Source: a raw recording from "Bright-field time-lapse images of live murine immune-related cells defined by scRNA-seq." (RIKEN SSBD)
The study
Single live mouse cells were filmed in bright field, then isolated by an automated cell picker and profiled by single-cell RNA sequencing, which gave each cell its type. One set covers three cell lines; the other, which includes this movie, covers primary peripheral blood mononuclear cells (CD4+ T, CD8+ T and B cells).

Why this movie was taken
It is one of many recordings in a collection pairing label-free images of single cells with a sequencing-based identity; it was not chosen for any event. It shows one primary CD4+ T cell. Nikon Ti2-E inverted microscope, 20x objective, greyscale transmitted light, one focal plane, no fluorescent marker: brightness is optical contrast and depends on focus. 30 frames, 1 min apart, 0 to 29 min. The field is 32 x 32 µm, enlarged 4x (bicubic) from 100 x 100 pixels, so 0.08 µm per pixel as shown, with fixed contrast. The crop appears to be re-centred on the cell in each frame (inferred), so travel across the dish cannot be read, and neighbours or debris may shift because the crop moves. Any other cell is of unknown type. No treatment is recorded; medium, temperature and substrate are unknown.

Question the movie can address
What do the outline, size and internal texture of a single CD4+ T cell look like over 29 minutes, and do they change?

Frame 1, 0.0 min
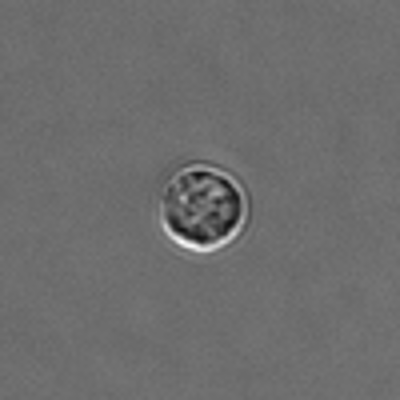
The cell is a primary mouse CD4+ T lymphocyte, identified by its transcriptome after filming. In general, a resting cell of this kind has a large nucleus of clumped, mostly silent chromatin filling most of its volume, with a thin rim of cytoplasm holding a few mitochondria and other organelles. A contractile actin cortex, linked to the membrane by ERM proteins, keeps it round in suspension. Chemokine or adhesion signals can polarise that cortex into a leading edge and uropod within minutes, whereas antigen-driven growth into a blast takes many hours. The half hour of filming can therefore reveal shape change, swelling, blebbing or internal rearrangement, but hardly growth or division.

At the start, the cell is rounded and unpolarised: its outline is nearly circular, about 6–7 µm across, with no lamellipodium, uropod or blebs, and no neighbour touches it. That size fits a small, probably quiescent lymphocyte. The smooth, continuous edge suggests an intact membrane under even cortical tension. The mottled interior probably combines chromatin clumps with overlying organelles, which cannot be separated without a label, and its contrast depends on focus. The brighter lower rim may reflect tilt or illumination, so I would not read it as polarity.

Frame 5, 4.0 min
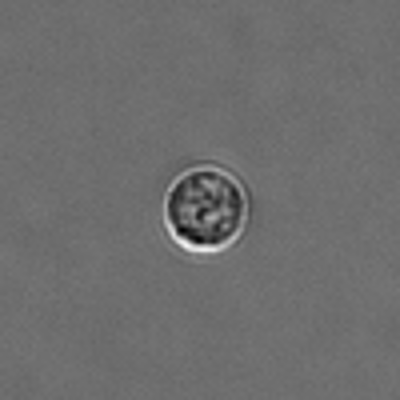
The T cell stays rounded and unpolarised, holding its diameter near 6–7 µm while its interior re-patterns from minute to minute. It looks slightly elongated at 1 min and slightly broad at 2 min, then nearly circular again. Such small, reversible departures fit a cortex that yields a little and recovers, or a slightly non-spherical cell turning. No protrusion grows and the cell does not swell steadily, so its cortical tension and volume control appear intact.

The dark and pale patches can hardly be matched between most frames, although a dark central spot may persist from 2 to 3 min. In other cells, interphase chromatin usually shifts by well under a micrometre per minute, so wholesale chromatin remodelling is unlikely. More probably, the weakly attached cell rolls, or its nucleus turns while organelles move around it; small focus changes could add to this. The bright rim keeps the same side while the interior changes, strengthening the case that it is optical.

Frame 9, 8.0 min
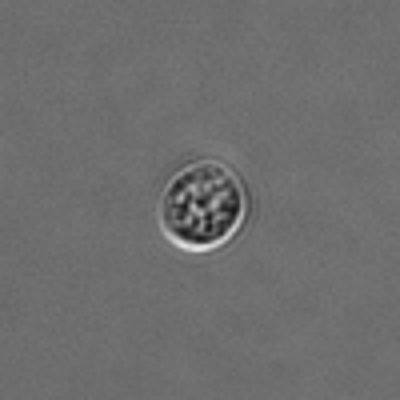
The T cell remains rounded overall, but its surface is more active than it was in the first minutes. At 5 min it carries a low bulge, about a micrometre wide, that interrupts the otherwise smooth rim, and by 6 min the bulge is no longer visible. This is probably a small bleb or ruffle. In other cells, a bleb forms where membrane briefly detaches from the cortex, and it retracts within a minute or two as actin and myosin reassemble beneath it. With only one frame showing it, rotation of the bulge out of view or a passing particle cannot be excluded.

The cell looks slightly tall at 7 min and is a tilted oval by 8 min, with one end somewhat narrower. Uneven cortical tension could cause this, as could the turning of a non-spherical cell. The cell shows no clear uropod or lamellipodium, so this is not yet polarisation. Its diameter stays near 7 µm, without swelling or sustained blebbing that would suggest injury, and its interior keeps re-patterning as before.

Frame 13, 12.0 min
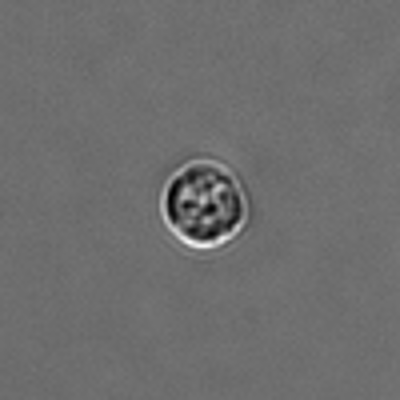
The T cell keeps deforming and recovering without settling into a polarised shape. The tilted oval of 8 min is nearly round by 9 min, so it was not the start of a uropod. At 10 min one flank bulges out over roughly 2 µm, with a faint rim and a small notch beside it. By 11 min that side is flatter and the cell tapers toward one end, and by 12 min it is nearly circular again, with a continuous rim.

This second brief bulge makes intermittent blebbing or ruffling more plausible, probably from local weakening and repair of the actin cortex. A tilting, uneven cell could still produce it, and defocus could fade the rim.

A compact dark spot may shift toward the cell centre between 10 and 12 min, by about a micrometre per minute; if it is the same structure, rolling or organelle movement would explain it. The diameter stays near 7 µm, arguing against swelling injury.

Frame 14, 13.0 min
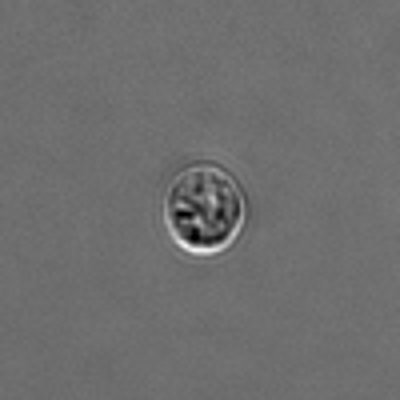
The T cell shifts from nearly circular to a smooth, slight oval, about 6.5 by 7 µm, with no bulge, leading edge or uropod. The even contour fits a cortex under restored, fairly uniform tension after the bulge at 10 min. Alternatively, a slightly non-spherical cell has turned to show a narrower profile. The small narrowing does not establish volume loss, because the rim also thins and gains a darker outer fringe, as a focal shift would produce.

The interior has re-patterned strongly within this minute. The paired dark spots near the centre give way to a dark bar near one flank, another spot close to the bright rim and a curved band between them. I cannot match these structures with confidence, so the inward path suggested for the dark spot from 10 to 12 min cannot be extended. Rolling of the cell or nucleus, with some change of focal plane, remains likelier than chromatin reorganising across the whole nucleus in a minute.

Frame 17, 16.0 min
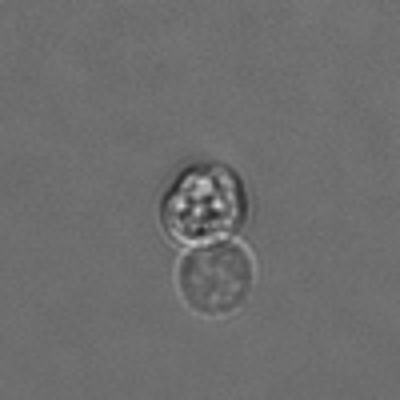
The T cell breaks its near-symmetry more strongly than before, and a second cell then appears against it. Still round at 14 min, by 15 min it stretches to about 7.5 by 6.2 µm, its most elongated shape so far, with one flank flattened and slightly indented between two blunt bulges. This probably reflects uneven actomyosin tension, perhaps early polarisation. At 16 min it is compact again but keeps a shoulder, without a clear uropod or leading edge. The dark outer fringe it shows at 14 min returns with a brighter interior at 16 min, so its height probably changes too.

The neighbour, round, paler and similar in size, was absent from the field at 15 min. To come from outside, it must have moved at least about 13 µm relative to the T cell in a minute, or it settled in from another height. Drift or settling is likelier than crawling by so round a cell. Division is unlikely: neither body is half-sized. The outlines meet or overlap, so adhesion or an immune synapse cannot be inferred, and the deformation began before any visible contact. The internal pattern changes again, so a tracking switch cannot be fully excluded, but the shared dark fringe suggests the textured body is still the T cell.

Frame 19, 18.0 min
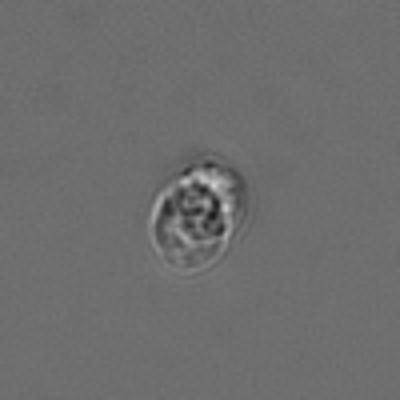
The T cell and its neighbour slide over one another in projection, probably because they lie at different heights. Their centres close from about 6 to 3 µm in the first minute. In the second, the spacing changes little while the pair's axis swings, so the neighbour shifts around the T cell's side. The pair shortens from about 12 to 9 µm, but parts of both rims remain traceable and cross the other body, which argues against fusion. Engulfment is also unlikely: no cup forms, and T cells are not typical phagocytes.

The neighbour's paleness at 16 min fits a cell sitting out of focus. Drift or settling could bring the cells together, and active crawling by either cannot be excluded, since the crop hides absolute movement. Staying together for two minutes permits weak adhesion but does not show it; no flattened, stable interface suggests a synapse. The dark, tangled interior now mixes both cells' optics, so neither nuclear nor cortical change can be read from it.

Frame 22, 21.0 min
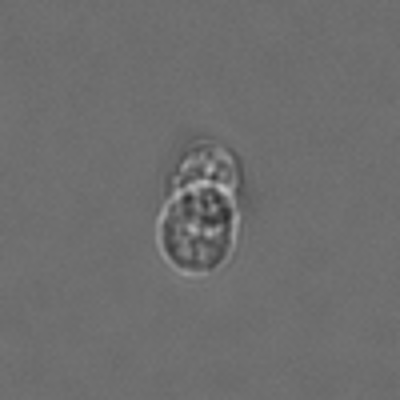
The two cells keep sliding over each other at different heights, nearly eclipsing by 19–20 min before partly separating. The pair shrinks from about 9 to 8 µm across, leaving only a crescent of one body exposed. Within the next minute it lengthens to about 11 µm, and two textured bodies reappear with one complete rim crossing between them. This strengthens the case against fusion or engulfment; the granular interior of the smaller exposed body also makes a large, clear bleb unlikely.

The bodies have approached, overlapped and parted while staying within a cell diameter for five minutes. That fits one-way drift less well than I suggested earlier, and makes weak tethering with rolling, or crawling by one cell, more plausible. The uneven edge and small bump near the junction could be surface ruffling, but no stable synapse is visible. The body with the complete bright rim is probably the neighbour, and the partly hidden one, dark-fringed and granular as the T cell was at 16–18 min, probably the tracked cell: the axis between them swings to one side and back without the two clearly changing places. The near-eclipse leaves an exchange possible.

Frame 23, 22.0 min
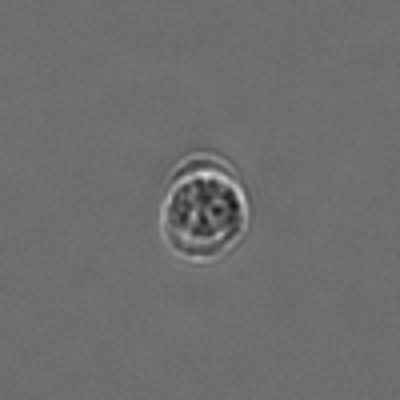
The two cells slide back over each other, reversing the separation seen a minute earlier. Their combined length falls from about 11 to 9 µm, and their centres close from roughly 4 to 2 µm, with the same partly hidden body, probably the T cell, still exposed on the same side. Approach, parting and renewed approach, all within one cell diameter, further weakens simple one-way drift. Loose tethering with rocking, or crawling by one cell over the other, fits better, though convection or jostling of unattached cells at different heights could do the same.

Each cell keeps its own boundary: one rim arcs beyond the other at both ends, and a shallow notch marks where they cross on one flank. Each still spans about 7 µm, so neither has been absorbed, and the nested look is probably projection. The exposed crescents look smooth, but they are less than 2 µm wide and bounded by two rims whose optical fringes would hide texture, so they need not be organelle-poor cytoplasm. The dark texture of the overlap sums both interiors. The bump at the junction is gone, consistent with a transient ruffle or with being hidden. I see no stable synapse-like interface.

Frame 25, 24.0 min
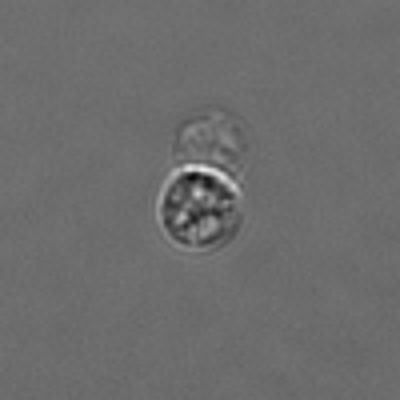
The two cells slide apart again, and each emerges as an intact, rounded body. Their centres separate from about 2 to 4.4 µm in the first minute but only to about 4.6 µm in the second, so the parting stalls with the outlines still overlapping. Two separable cells, each roughly 6–7 µm across, again argue against fusion or engulfment. Repeated overlap and parting still fits loose tethering, crawling or jostling, and no broad flattened interface suggests a synapse.

The emerging body fades to about half the contrast it had at 21 min, probably because it is leaving the focal plane. It has stayed on the same side as the dark-fringed T cell of 16–18 min, so it is probably the tracked cell. The sharper, bright-rimmed body would then be the neighbour, which was the pale one at 16 min; the two cells seem to have exchanged places in height relative to focus. An unseen sideways exchange during the near-eclipse remains the alternative.

The sharper cell is nearly circular without a uropod. Its rim fades along one flank by 24 min, perhaps from a shallow bulge or tilt. Its coarse clumps reach almost to the edge, and the pattern still changes between minutes, consistent with rolling or focus change.

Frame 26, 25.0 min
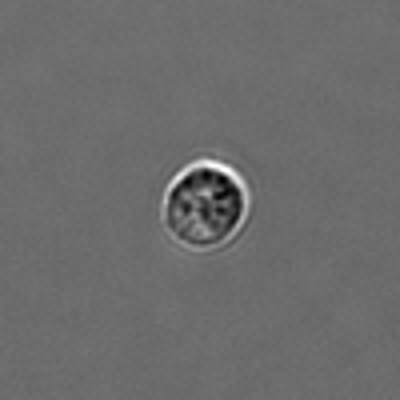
The two cells have parted: the fading body is gone and the sharper cell sits alone, with a single rim. To leave sideways, it had to move at least about 14 µm relative to its partner within a minute, from under 5 µm to beyond the field. In lymph nodes naive T cells average 12–15 µm/min, but in vitro they are typically immotile without prior activation [PMC4629691], and the body had no elongated, crawling shape at 24 min. Its contrast had already halved, so lifting out of focus, perhaps with drift, is likelier; complete eclipse is possible, but no second outline shows. The abrupt loss mirrors the neighbour's arrival and argues against a durable synapse, weakening the tethering I favoured earlier, though a brief, weak contact remains possible.

By position and rim, the departed body was probably the tracked T cell, and the remaining cell probably the neighbour. Its rim is brightest on the side opposite to the T cell's in the first 13 min, which fits a different cell but could also follow a change of height. It is intact and about 7 µm across, with no blebs, uropod or visible membrane strand left by the contact. The rim that had faded along one flank is continuous again, so any bulge or tilt there was transient. A slight blunt corner faces where the other cell lay, perhaps residual uneven cortical tension. The interior has re-patterned again, consistent with rolling or a focal shift.

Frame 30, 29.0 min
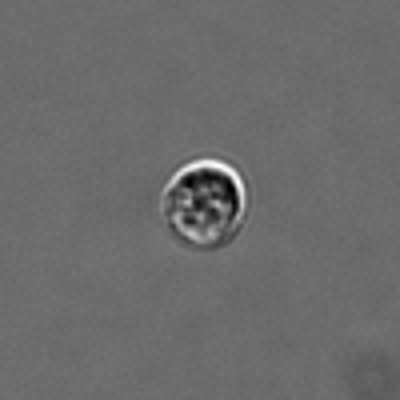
The remaining cell, probably the former neighbour, goes on deforming and recovering on its own, much as the tracked T cell did before the encounter. It broadens to about 7.2 by 6.5 µm at 26 min, with a poorly outlined flank that may be a shallow bulge, then rounds up by 27 min. At 28 min it lengthens to about 7.5 µm and tapers toward one blunt end beside a flattened flank; by 29 min it is nearly round again. If these are two different cells, such restlessness is shared by both rather than peculiar to one, and the earlier episodes came before any visible contact. Changing cortical tension probably contributes, as could turning of an uneven cell. The faded far rim and small notch at the end may partly reflect focus.

A faint, blurred body enters the field by 28 min, almost 20 µm away and on the opposite side from where the other cell was lost. It may be a cell at another height, but cannot be identified as the departed one.

Over 29 minutes, the field probably shows one cell and then another, each with reversible shape changes and shifting internal texture, but no sustained polarisation, growth or swelling.

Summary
A resting CD4+ T cell is mostly nucleus inside a thin cytoplasmic shell, and its actomyosin cortex holds it round while yielding to small local imbalances of tension. For the first 14 min this cell stays 6–7 µm across, repeatedly deforming and recovering: it carries brief bulges at 5 and 10 min and is oval at 8 and 13 min. At 15 min it stretches to about 7.5 by 6.2 µm. A second cell of similar size appears against it at 16 min. Until 24 min the two overlap, part and overlap again, probably at different heights, each keeping its own rim (18, 22 min), so fusion or engulfment is unlikely. By 25 min one cell is gone. The one that fades and leaves is probably the original, and the one that stays is probably the newcomer; it too changes shape and is nearly round at 29 min. Internal texture shifts throughout, more likely from tumbling, organelle movement and focus than from chromatin remodelling. Weak contact is possible; a synapse is not shown.

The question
The movie answers this for about 15 minutes. The outline is round to slightly oval and does change, but reversibly: compare 0 and 12 min with the bulges at 5 and 10 min and the stretch at 15 min. No uropod or leading edge persists; a polarised CD8+ T cell in another recording of this collection is mostly 1.5–2.5 times longer than wide, whereas this cell stays within about 1.2. Size stays near 7 µm with no sustained swelling or growth, although width in one focal plane is not volume. The interior is coarsely mottled and re-patterns between most frames; turning one image in its plane rarely recovers the next, so simple spinning is not enough, but without a label the movie cannot separate nuclear change from tumbling or focus. From 16 to 24 min overlap obscures the cell. After that the subject is probably a different cell, so size and shape at 29 min should not be read as the end state of the cell at 0 min. Cells were picked after filming, so the CD4+ label may belong to the cell that remained.

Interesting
1. The subject probably changes during the encounter. The bright-rimmed newcomer stays on one side of the dark-fringed T cell as their axis swings and returns (16–24 min), and the T cell is on the side that fades. The brighter rim lies on one side until 13 min and on the opposite side from 25 min, which fits two cells but could also follow a change of height. Confidence: moderate for the change of cell, high for the rim reversal, low for its cause. Test: uncropped z-stacks with a distinct label in each cell, checked against the picked cell.

2. Shape fluctuates before any visible contact, and again in the cell left afterwards, so contact is not required. This could be basal cortical activity or an uneven cell turning. Confidence: moderate for the fluctuation, low for an active cause. Test: fast imaging with labelled F-actin, with and without myosin or ROCK inhibition.

3. The cells stay within about one diameter for eight minutes, then separate abruptly. This could be transient adhesion, crawling or jostling by flow. Another CD4+ recording in the collection shows a similar overlap lasting over ten minutes, so such encounters are not unique to this pair. Confidence: low for the cause. Test: uncropped 3D tracking with LFA-1 blockade, calcium imaging, and beads to report flow.

